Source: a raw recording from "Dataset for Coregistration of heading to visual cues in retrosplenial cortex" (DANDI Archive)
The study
The authors ask how mouse retrosplenial cortex aligns the sense of heading with visual landmarks. Awake, head-fixed mice walk with the floor of an air-floated circular chamber that a motor turns around them, so heading relative to the wall cues changes while the head stays still. Local neurons, or axons arriving from anterodorsal thalamus or higher visual areas, are imaged through a cranial window.

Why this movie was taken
It is one of many recordings, not chosen for what it shows. Male mouse SKKS097 (wild type) has axons and boutons from higher visual areas AM/PM virally labelled with GCaMP (6s in the file, 7b in the paper), brighter when an axon is active. Identical cues are on opposite walls; whether lights were on is not recorded. One two-photon fluorescence panel, 1.82 µm per pixel, about 690 µm across. 180 frames, 0.3 s apart, 0 to 53.7 s, an excerpt of a longer recording; each averages 3 raw frames, with 2x2 binning, light smoothing and fixed contrast. No motion or bleaching correction. Chamber still 0 to 3.8 s (heading 129°), then turning at about 19°/s to the end; full turns completed at 22.9 and 41.7 s.

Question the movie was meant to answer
Does the fluorescence of these axons change with chamber rotation or heading, and if so where and when?

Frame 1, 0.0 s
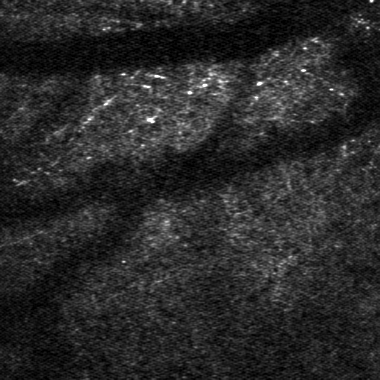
The tissue is superficial retrosplenial cortex, where axons from neurons in the higher visual areas AM/PM branch and form boutons. Only these incoming axons carry GCaMP, so the local neurons they contact are invisible here. When a spike reaches a bouton, calcium channels open, and the calcium that enters binds GCaMP and brightens it; the sensor then fades over roughly a second, blurring individual spikes. Through this input retrosplenial cortex can receive visual landmark signals to combine with head direction signals, which are known to arrive from anterodorsal thalamus. Turning the chamber will sweep the wall cues past the mouse, and because opposite walls look identical, a purely visual axon could respond twice per turn, provided the lights are on.

For now the chamber is still at 129°. Fine axon segments, some beaded with probable boutons, and compact bright spots stand out from a haze of unresolved axons, most densely in the strip of cortex between the two broad dark bands. Those bands are probably surface blood vessels, which carry no sensor and shadow the tissue beneath, so darkness there does not mean silent axons. The brightest boutons may be active, or may simply hold more GCaMP or lie in better focus; one frame cannot separate these, so it serves as the stationary baseline.

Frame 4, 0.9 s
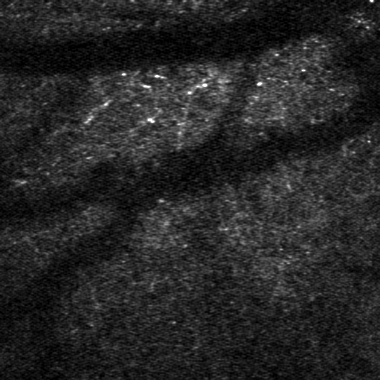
With the chamber still at 129°, the AM/PM axons dim together: the fluorescence of vessel-free cortex falls by about 10% within 0.9 s, on both sides of the lower vessel. Nothing is turning, so this is probably calcium clearing as some earlier, widespread activity wanes, although a very slow change of depth could contribute.

Against this fall, a few fibres go the other way. In the cortex between the two vessels, one thin, beaded axon running toward the lower vessel was faint at first and nearly doubles its contrast by 0.6 s, and a short stretch joining two bright boutons above it also fills in. Meanwhile the long oblique axon and a faint fibre beyond the lower vessel fade.

Calcium entering with a few spikes could light up a fibre this quickly, as ongoing activity perhaps linked to walking or to the stationary view. The tissue shifts sideways by less than 1 µm and the pattern of boutons holds, so a gross change of plane is unlikely, but a thin axon can be lost with a very small one. The most compact boutons largely persist, which suggests steady activity or high resting GCaMP.

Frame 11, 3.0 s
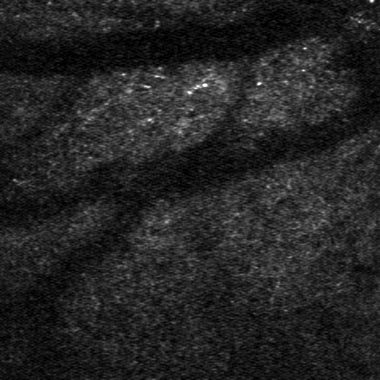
The AM/PM axons keep dimming together while the chamber is still, with about another 10% lost between 0.9 and 3.0 s and no rotation to explain it. Frame after frame the same boutons persist, so activity waning across this input remains the likelier reading, with slow drift in depth as the alternative.

Individual fibres add their own time courses. The beaded axon above the lower vessel is strongest from 0.6 to 1.8 s and then weakens gradually. A thin, straight fibre that meets it climbs from about 0.9 s to its clearest at 2.7 s and is still nearly as strong at 3.0 s. A rise of this kind in one fibre, while its surroundings dim, suits calcium building over several spikes. The long oblique axon does the opposite, falling to about 40% of its starting contrast, its bright stretches giving way to a fainter line.

The row of boutons beneath the upper vessel stays bright throughout, probably from sustained firing or high resting GCaMP, but the brightest are at the top of the display range and could hide changes. The mid-strip bouton begins to dim at 2.7 s. This falling baseline is what any rotation response must exceed.

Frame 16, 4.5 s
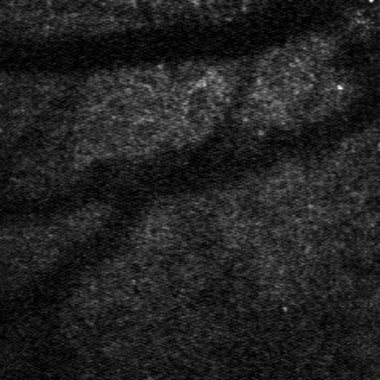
Less than a second into rotation, after only about 13° of turning, the AM/PM axons show no rise in shared brightness; it falls slightly, and the imaged plane has probably slipped to a different depth. The row of boutons beneath the upper vessel is still partly bright at 4.2 s, with the chamber already turning, yet in the next frame it and nearly all other bright boutons between the vessels dissolve together into haze. GCaMP clears too slowly for such a loss, even if every axon stopped firing at once, and most of the diffuse axonal signal persists.

The slip seems to build up before the floor moves. Through 3.0 to 3.9 s the tissue sits about 1 µm to one side, and the mid-strip bouton and a stretch beneath the upper vessel are already fading. Turning may have completed the shift, for example if the mouse braced or changed its gait, but it need not have started it; behaviour is not visible here.

A bouton at the far end of the strip and another deep beyond the lower vessel now stand out. Both were already detectable at 4.2 s, so some activity is possible, but new focus could equally reveal them.

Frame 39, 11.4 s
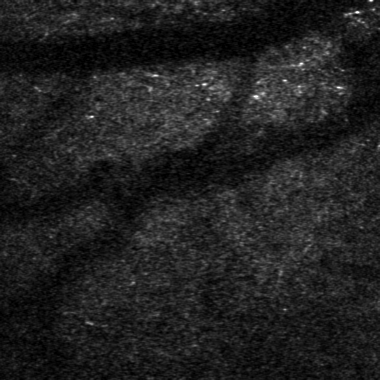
The AM/PM axons still give no shared rise to turning. Their common brightness recovers by about 10% from the slip at 4.8 s, no higher than just before it, and then drifts down. This is unusual: in four other recordings of this pathway, one from this mouse, shared brightness rises by about 25 to 65% within 3 s of the start of turning. Activity was perhaps already raised, or the mouse reacted less this time.

Many boutons are sharp again by 5.7 s, but not the same set. The near-side swelling of the pair beneath the upper vessel stays lost, while the other and the bright stretch return, so the brain has settled at a slightly different depth. The mid-strip bouton is bright from 5.1 to 6.3 s, flickers at 8.4 s and is gone by 9.0 s, whereas one nearer the strip's near end stands out at 7.8 s.

A long, thin axon beyond the lower vessel quadruples its contrast between 6.0 and 6.6 s, holds to about 9 s and fades gradually by 11.4 s, roughly 40° to 140° into the turn. The fast rise and slow fall suit a run of spikes, though a neighbouring fibre waxes over much the same period, so a slow tilt remains possible. If the axon responds to the repeated wall cues, it should reappear at about 16 to 20 s, half a turn later.

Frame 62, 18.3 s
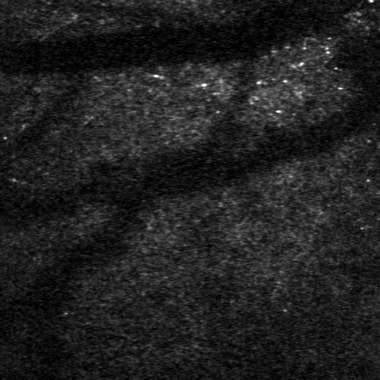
The AM/PM axons still show no clear shared rise as the turn passes three-quarters of a circle; their common brightness wanders by only a few percent, with a rise of about 8% around 12 s that follows a small slip in focus. The long axon beyond the lower vessel fails its first test. It does not clearly return between 15.9 and 18.3 s, when it should meet the matching view on the opposite wall; only faint fragments remain. That weakens the repeated-cue explanation, though it could be out of focus, or the lights could be off.

A bouton beside the thin vessel branch crossing the strip is faint through 14.7 s, then doubles within one frame at 15.3 s and stays bright with fluctuations, dimmest near 18.0 s. Another bouton just across the branch appears over the same 0.6 s and also persists, while neighbours beneath the upper vessel stay bright throughout. Two boutons of one axon firing together could do this, but so could a local shift in depth, and a gain that lasts more than 3 s is not a brief calcium transient. If tuned to a repeated view, the first bouton should brighten again near 25 to 26 s; if tuned to one heading, near 35 to 36 s.

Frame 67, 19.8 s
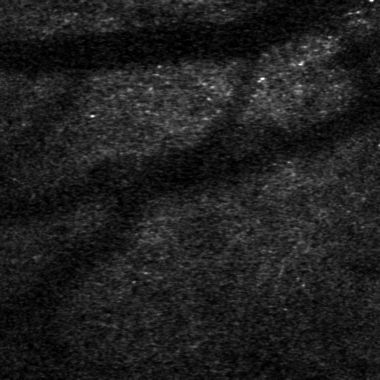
The AM/PM axons again slip out of the imaged plane at 19.8 s, after about 300° of turning, so their abrupt change is probably not a heading response. A bright bouton of the row beneath the upper vessel holds until 19.2 s and has lost more than half its contrast by 19.8 s, too fast for GCaMP decay, while different boutons appear, including a bright one toward the strip's near end. Shared brightness dips by only a few percent. Because rotation was steady here, the floor starting to move cannot be the only trigger for such slips; a stride or postural adjustment is a plausible guess.

The bouton beside the vessel branch is still bright at 19.5 s, before it and its partner across the branch vanish with their neighbours. That is the behaviour expected of boutons leaving focus, not of a transient running its course.

Beyond the lower vessel, a short oblique stretch of axon is clearest at 19.5 s, within the predicted half-turn window. It is not the long axon: it lies to one side of it and has been visible at similar strength, on and off, since the stationary period. It therefore does not restore the repeated-cue explanation.

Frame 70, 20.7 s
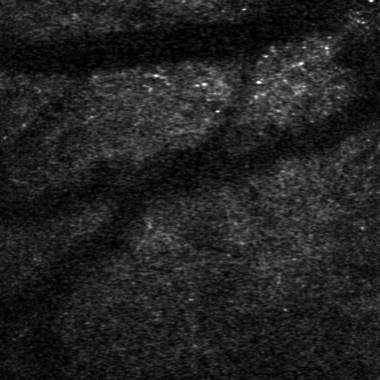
The AM/PM axons slide back into the imaged plane, so the loss at 19.8 s was a brief change of depth rather than silence. The boutons beneath the upper vessel are still blurred at 20.1 s, but by 20.4 s a short bright axon stretch, a pair of boutons and the candidate bouton beside the vessel branch reappear together and stay sharp at 20.7 s. Many separate axons are unlikely to stop and restart in step within about 0.6 s, or roughly 11° of turning. The bright near-end bouton that appeared with the slip dims from 20.1 s and is faint by 20.7 s, as expected if it lies at the other depth.

Beyond the lower vessel, a short, thin axon with a brighter swelling, faint at 20.4 s, is clear at 20.7 s. Spikes could have lit it, but it follows the refocusing so closely that depth may explain it; whether it fades while its neighbours stay sharp would help decide.

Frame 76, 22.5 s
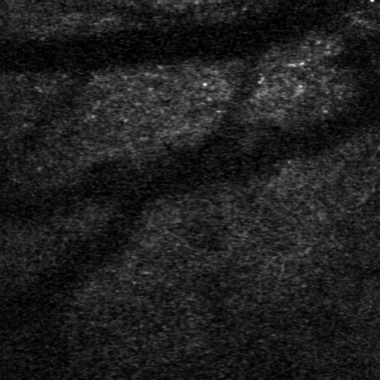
The AM/PM axons still show no common response as the first full turn nears completion, and the plane slips again, less completely, at 22.5 s. Until 22.2 s the pair of boutons and the bright stretch beneath the upper vessel stay largely sharp; one frame later the stretch and one bouton of the pair are nearly lost, while the other bouton persists. Slips at such different points in the turn argue against a heading response and fit brain movement.

Before this slip, the thin axon with a swelling beyond the lower vessel weakens, unevenly, from 20.7 to 22.2 s while those boutons hold. That modestly favours calcium clearing after spikes, although its flicker still allows local depth changes.

A curved axon at the strip's lower edge and a thin fibre across the vessel stand out at 22.2 s and are lost by 22.5 s. Spikes could have brightened them, but the loss is too fast for GCaMP decay, so their disappearance is probably defocus.

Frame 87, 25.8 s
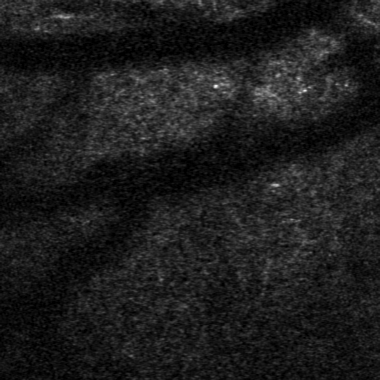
The AM/PM axons begin the second turn with a shared dimming, not a rise, and the pattern follows brain position more than heading. As the cortex moves up to about 5 µm sideways, first one way and then another, shared brightness drops from about 22 s, partly recovers near 24 s and is lowest, more than 10% down, by 25.8 s. A bright bouton beside the vessel branch is clear from 22.8 to 24.0 s, lost at 24.6 s, dim at 25.2 s and bright at 25.8 s. Beyond the lower vessel, another follows much the same pattern from 23.1 s. When both weaken at 24.6 s, a pair of boutons on the other side of the branch, last sharp at 22.5 s, returns. Two sets of boutons swapping like this suggest tissue moving between depths.

The repeated-view test at 25 to 26 s is therefore inconclusive: the bright bouton at 25.8 s lies apart from the earlier candidate, and it was already bright well before that window.

Above the upper vessel, a short axon stretch brightens from 23.4 s and flickers through 25.8 s despite the swap. It may be active, though new focus remains possible; a return near 35 s or 44 s would support tuning.

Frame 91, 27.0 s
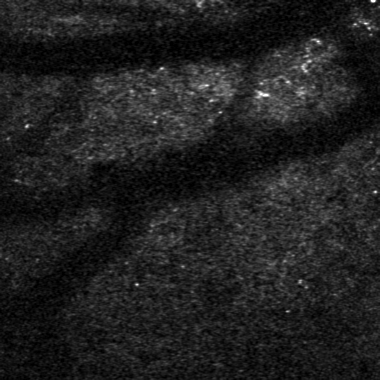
The AM/PM axons probably slide through another change in depth, about 80° into the second turn. A thin axon along the strip's lower edge, probably the curved one seen at 22.2 s, sharpens at 26.7 s and is lost at 27.0 s. Again it appears just before the strip's boutons change together, as if it lies at a depth crossed on the way. Beyond the lower vessel, the bright bouton flickers through 26.4 s and is gone at 26.7 s, while scattered boutons there begin to emerge. The bouton beside the vessel branch holds until 26.7 s, so the two are not strictly paired; a slight tilt of the brain could explain the lag. By 27.0 s a bright stretch beside the branch and many boutons at the strip's far end are sharp.

The axon stretch above the upper vessel also fades at 27.0 s, which weakens its case for activity. The long axon beyond the lower vessel, visible near this heading one turn ago, has not clearly returned, though unstable focus leaves that test inconclusive.

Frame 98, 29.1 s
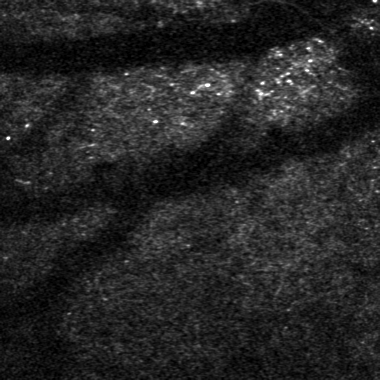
The AM/PM axons settle toward a depth that shows the strip's boutons, and then, about 110 to 120° into the second turn, the whole field starts to brighten. Until 28.5 s the changes fit refocusing: three boutons beyond the lower vessel are visible through 27.6 s and lost by 28.2 s, while a mid-strip bouton strengthens, another emerges at the strip's near end, and the beaded stretch beneath the upper vessel returns. Shared brightness hardly moves during this exchange.

Between 28.8 and 29.1 s it jumps by about 12%, in the haze of unresolved axons as well as in boutons, and on both sides of the lower vessel. Focus can swap boutons, but it less readily brightens so many axons at once, so calcium is probably rising across much of this input. The vessel shadows brighten far less than the tissue, which argues against stray light, though a small sideways movement at the same moment keeps some depth change possible.

The long axon beyond the lower vessel shows no clear return through its one-turn window, which ends near 28 s.

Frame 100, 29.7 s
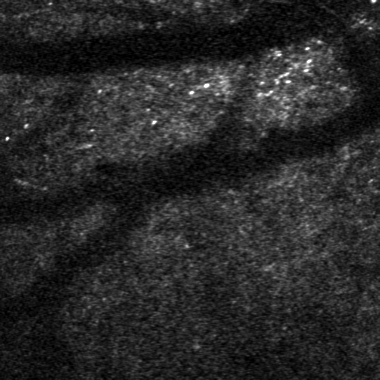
The AM/PM axons brighten together: over these 0.6 s, about 120 to 130° into the second turn, shared brightness climbs another 10%, to about 30% above its level at 27 to 28.5 s. The haze of unresolved axons rises on both sides of the lower vessel while most of the strip's boutons keep their places, so a widespread increase in firing is the likeliest cause. Arousal or walking could drive it without any visual cue; in mouse retinal axons, for example, bouton activity varies with running speed and pupil size even in darkness (PMC7427318). Neither is recorded here.

The plane also slips slightly. At 29.4 s one bouton at the vessel's edge disappears as another, nearer the strip's near end, emerges and stays, and the mid-strip bouton's fainter neighbour is lost within one frame, which is fast for GCaMP decay. The axon stretch joining the two swellings beneath the upper vessel fades by 29.7 s against the general rise, most simply because so thin a process drops out of focus. The swellings themselves and the mid-strip bouton are at the top of the display range, so they cannot show whether they join the increase.

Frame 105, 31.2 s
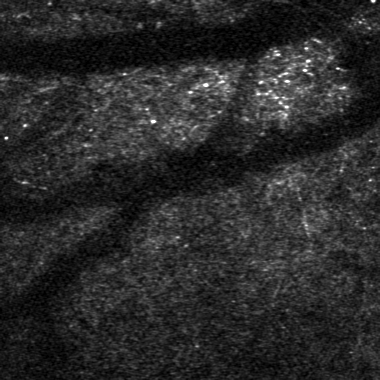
The shared brightening of the AM/PM axons reaches its plateau as the second turn passes from about 130° to 160°, roughly 35 to 40% above its level at 27 to 28.5 s. Because the strip's main boutons hold their places and the gain includes unresolved haze, it probably reports raised calcium in many axons. At the strip's far end a group of boutons toward the lower vessel strengthens from 30.0 s, and fine axons across the strip look crisper by 31.2 s; activity would make thin axons stand out in this way, although some refocusing may add to it.

Beyond the lower vessel, one thin axon climbs out of the haze from 29.4 s as part of this event and is a clear, beaded line by 31.2 s. Its gradual rise over about 2 s suits calcium building over many spikes. A return near 40.6 s would suit a repeated view, and one near 50 s a single heading.

The timing calls for caution. Turning has been steady since 3.9 s, so the start of motion did not trigger the event, and the first turn showed nothing of this size at the same heading. A change in arousal or gait is therefore at least as likely as a response to this view.

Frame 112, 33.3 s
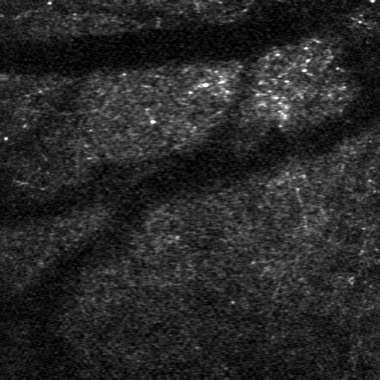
The AM/PM axons pass the halfway point of the second turn as their shared brightening begins to wane, about 7% below its peak by 33.3 s but still well above the level before 28.8 s. A plateau and fall lasting seconds outlive a single GCaMP transient, so firing was probably sustained and is now easing. The brain stays near one depth: the mid-strip bouton and the two swellings beneath the upper vessel remain bright, and the thin stretch joining them is filled in again from 32.4 s, through spikes or slight refocusing.

The thin axon beyond the lower vessel goes on brightening and peaks at about 32.7 to 33.0 s. The part nearer the vessel, with a bouton at its end, gains latest, but both parts are near their strongest together and both are lower by 33.3 s. A spike sweeps an axon this short within milliseconds, so the small lag may reflect a slight tilt, while the common rise and fall favours calcium.

A small cluster deeper beyond that vessel appears at 32.4 s and persists. Some far-end boutons dim by 33.3 s while others hold, so local depth changes probably continue.

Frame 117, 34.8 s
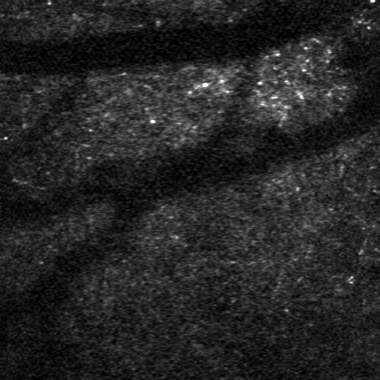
The AM/PM axons go on dimming together, by roughly another 10%, from about 200° to 230° into the second turn, as the widespread activity of the previous seconds probably subsides. The strip stays near one depth, with the mid-strip bouton and the two swellings beneath the upper vessel still bright, so the fall is not simply loss of focus.

Beyond the lower vessel, the thin axon fades with it. Its contrast drops at 33.6 s and is about half its peak by 34.5 s, leaving a faint line and the bouton at its near end. Fading over more than a second, after a gradual rise and in step with the tissue, makes this the best calcium transient so far, although a deeper bouton also disappears by 33.9 s and some tilt is possible.

At the strip's far end, a short, elongated bouton or axon piece goes its own way: it becomes prominent at 34.2 s and stays bright to 34.8 s while the general signal falls. A local calcium rise is plausible, but nearby boutons toward the lower vessel weaken, so refocusing is not excluded. A return near 43 to 44 s would favour a repeated view.

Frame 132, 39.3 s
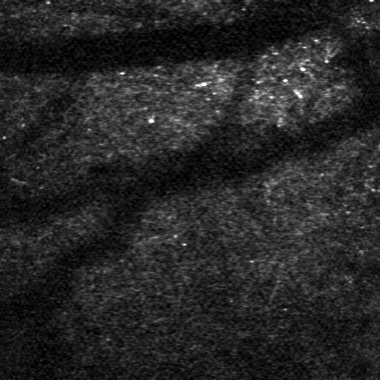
The AM/PM axons keep dimming together until about 37 s, then brighten again modestly, by several percent, by 39.3 s, with the increase largest in the strip. This second, smaller rise comes a little under half a turn after the large one, so it could be a weak response to the matching view, but one unequal pair of events cannot separate that from arousal or gait. From about 230° to 315° into the second turn the strip stays close to one depth: the mid-strip bouton and the brightest swelling beneath the upper vessel persist, though that swelling's near-side neighbour fades from about 37.5 s.

The elongated bouton or axon piece at the far end weakens by 37.2 s, recovers by 37.8 s and is prominent at 39.3 s, partly in step with the shared signal. Its prominence across much of this interval argues against a brief response to one view and makes the 43 to 44 s test less decisive.

No bouton beside the vessel branch shows a clear isolated rise at 35 to 36 s, so single-heading tuning gains no support.

Beyond the lower vessel, the deeper cluster fades after 37.2 s, while a short axon and two boutons closer to that vessel are clear by 39.3 s; this exchange suits tilting tissue.

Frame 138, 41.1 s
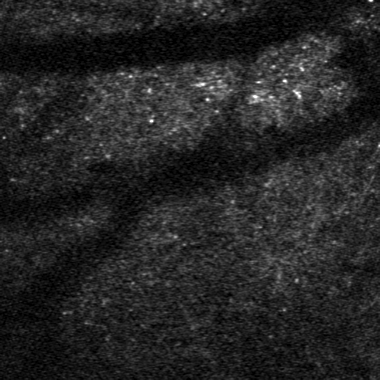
The modest shared rise in the AM/PM axons peaks at 39.6 to 39.9 s and then eases by a few percent, as the second turn runs from about 315° to 350°; the plane probably eases slightly to a new depth at the same time. The mid-strip bouton and the bright swelling beneath the upper vessel persist but dim, and fine axons and boutons at the strip's far end blur. Meanwhile, a second bouton emerges above the mid-strip one at 40.2 s, another sharpens on the near side of the vessel branch, and a cluster just across it brightens through 41.1 s. Calcium rises could explain these persistent gains, but their coincidence with losses nearby favours refocusing.

Beyond the lower vessel, the short axon and one of its two boutons largely fade by 40.2 s, while another bouton appears by 40.5 s and then weakens. The thin axon tested for a half-turn return near 40.6 s shows no clear reappearance, even though the shared signal rose just before. Repeated-view tuning of that axon gains no support, though the depth change leaves the test inconclusive.

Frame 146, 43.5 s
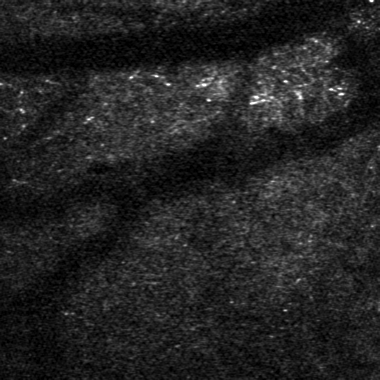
The AM/PM axons start their third turn without a common response, and the brain probably continues easing to a new depth. The mid-strip bouton weakens, unevenly, from 42.0 s and is faint by 43.5 s, and the bouton above it is lost by 42.3 s. Meanwhile, two boutons beneath the upper vessel stand out from 42.3 s and stay bright. The cluster just across the vessel branch resolves into a sharp, beaded axon stretch, and a pair at the far end and several boutons at the near end also sharpen. Some of these axons could be firing more, since the gains last a second or more, but such widespread crispness alongside nearby losses favours refocusing.

What is probably the elongated bouton at the far end stays bright throughout. With no isolated rise at 43 to 43.5 s, it gives no support to repeated-view tuning. The axon stretch above the upper vessel has not clearly returned so far.

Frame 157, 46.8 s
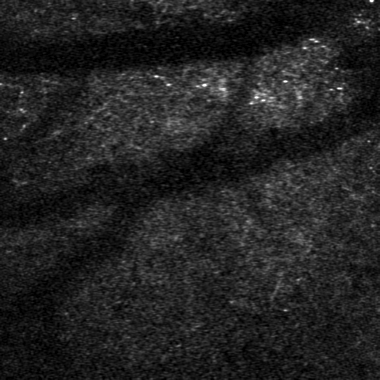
The AM/PM axons still show no common rise from about 35° to 95° into the third turn; their shared brightness sinks slowly by about 5%, and the brain probably keeps easing through depth. Two boutons beneath the upper vessel persist, while a third beside them fades by 46.2 s. Toward the near end, a bright bouton gives way to a faint, oblique fibre. Just across the vessel branch, the beaded stretch stays sharp through 45.6 s, then breaks into separate boutons by 46.8 s. Calcium clearing from the thin shaft could do this, but mixed gains and losses nearby again favour refocusing. The elongated bouton at the far end is bright until about 45 s and then weakens, to little more than half its contrast by 46.8 s. It has been prominent for most of a turn, so it follows neither one heading nor one view.

Beyond the lower vessel, a short, thin axon flickers, weaker at 44.1 s and clearer by 46.2 to 46.8 s. It is not the long axon of the first turn, which lay to one side and does not return. This short axon has been visible on and off through all three turns, at many headings, so its clarity here says little about tuning.

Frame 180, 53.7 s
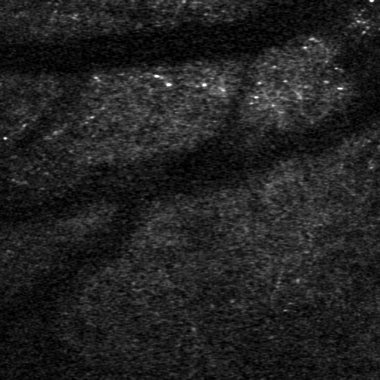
The AM/PM axons end the excerpt about 230° into the third turn, without a common response to heading: shared brightness changes by only a few percent, close to its level in much of the first turn. Passing the headings at which the whole field brightened one turn earlier brings a rise of only about 3% near 50.4 s, so that large event does not repeat. The two boutons beneath the upper vessel persist across a wide range of headings, which suggests sustained calcium or high resting GCaMP. Toward the near end, another bouton beneath the upper vessel stands out from 50.4 s and the oblique fibre becomes beaded, probably through refocusing.

Across the vessel branch, the elongated bouton or axon piece at the far end has faded to its weakest by 50.1 s, then triples or more by 51.3 s and is fainter through 53.7 s. That time course suits a burst followed by calcium clearing, but nearby boutons sharpen too, and this structure has been bright at many headings before.

Beyond the lower vessel, the short, thin axon stays faintly visible, flickering as before, with no link to one heading. Overall, these frames give no convincing heading response, but tissue movement could hide small ones.

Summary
Axons from higher visual areas AM/PM enter superficial retrosplenial cortex, where their boutons could supply landmark signals. Spikes let calcium into boutons, brightening GCaMP, which then fades over about a second.

While the chamber was still (0 to 3.8 s), the axons dimmed together by about 20%. Turning brought no shared rise; instead most boutons between the vessels blurred at 4.5 s, and a partly different set was sharp by 5.7 s. Similar abrupt exchanges followed at 19.8, 22.5 and 24.6 to 25.8 s, the last with sideways movement of up to 5 µm. They outpace GCaMP decay and replace some boutons with others, so the brain probably moved through the focal plane.

From 28.8 s the whole field brightened, by about 37% at 31 to 32 s, in haze and boutons on both sides of the lower vessel; it waned to about 37 s, and a smaller rise peaked near 39.9 s. One thin axon beyond the lower vessel rose and fell with the large event. Brightness then sank slowly, while an elongated bouton at the far end flared at 51.3 s.

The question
Only partly answered. Fluorescence does change across the field, but not in a way tied to turning or heading. There was no rise at the start of rotation, although four other recordings of this pathway rise by about 25 to 65% within 3 s. The large rise began about 113° into the second turn, long after turning became steady. At similar headings shared brightness rose only about 8% in the first turn, just after a small slip, and 3% in the third. A twofold fit to heading stands out little from neighbouring periods. Candidate axons at 6.9, 15.3 and 31.2 s gave no convincing repeats. Depth changes, fewer than three turns, unknown lighting and clipping of the brightest boutons could hide real tuning.

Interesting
1. A tissue-wide brightening during steady rotation. Raised arousal or walking may have driven many AM/PM axons together; bouton activity in mouse retinal axons follows running speed and pupil size (PMC7427318). The rise is certain, calcium is its likely cause, and arousal is a guess; depth change or altered laser power or window clarity is not fully excluded. Pupil and paw video with a calcium-independent marker would test it. The smaller rise 8 s later, nearly half a turn on, makes a repeated-view response worth testing over many turns with lights on and off.

2. Boutons that leave and return. The mid-strip bouton and a swelling beneath the upper vessel are bright at 0 to 3 s, lost for much of the first turn, and bright again from about 28.5 to 37 s. The brain may revisit preferred positions, perhaps set by posture or gait; axial shifts of a few micrometres are known to mimic activity in boutons of behaving mice (PMC7318612). I am fairly confident about depth, but the cause is a guess. Fast volumetric imaging would test it.

3. A persistently bright bouton. One beneath the upper vessel, near the branch, is bright at 0.0, 18.3, 34.8 and 53.7 s and vanishes only when the plane slips. It may fire tonically, be large, or hold excess sensor. It sits at the top of the display range, so smaller changes would not show. A structural marker and local silencing of AM/PM, with focus corrected, could separate these.

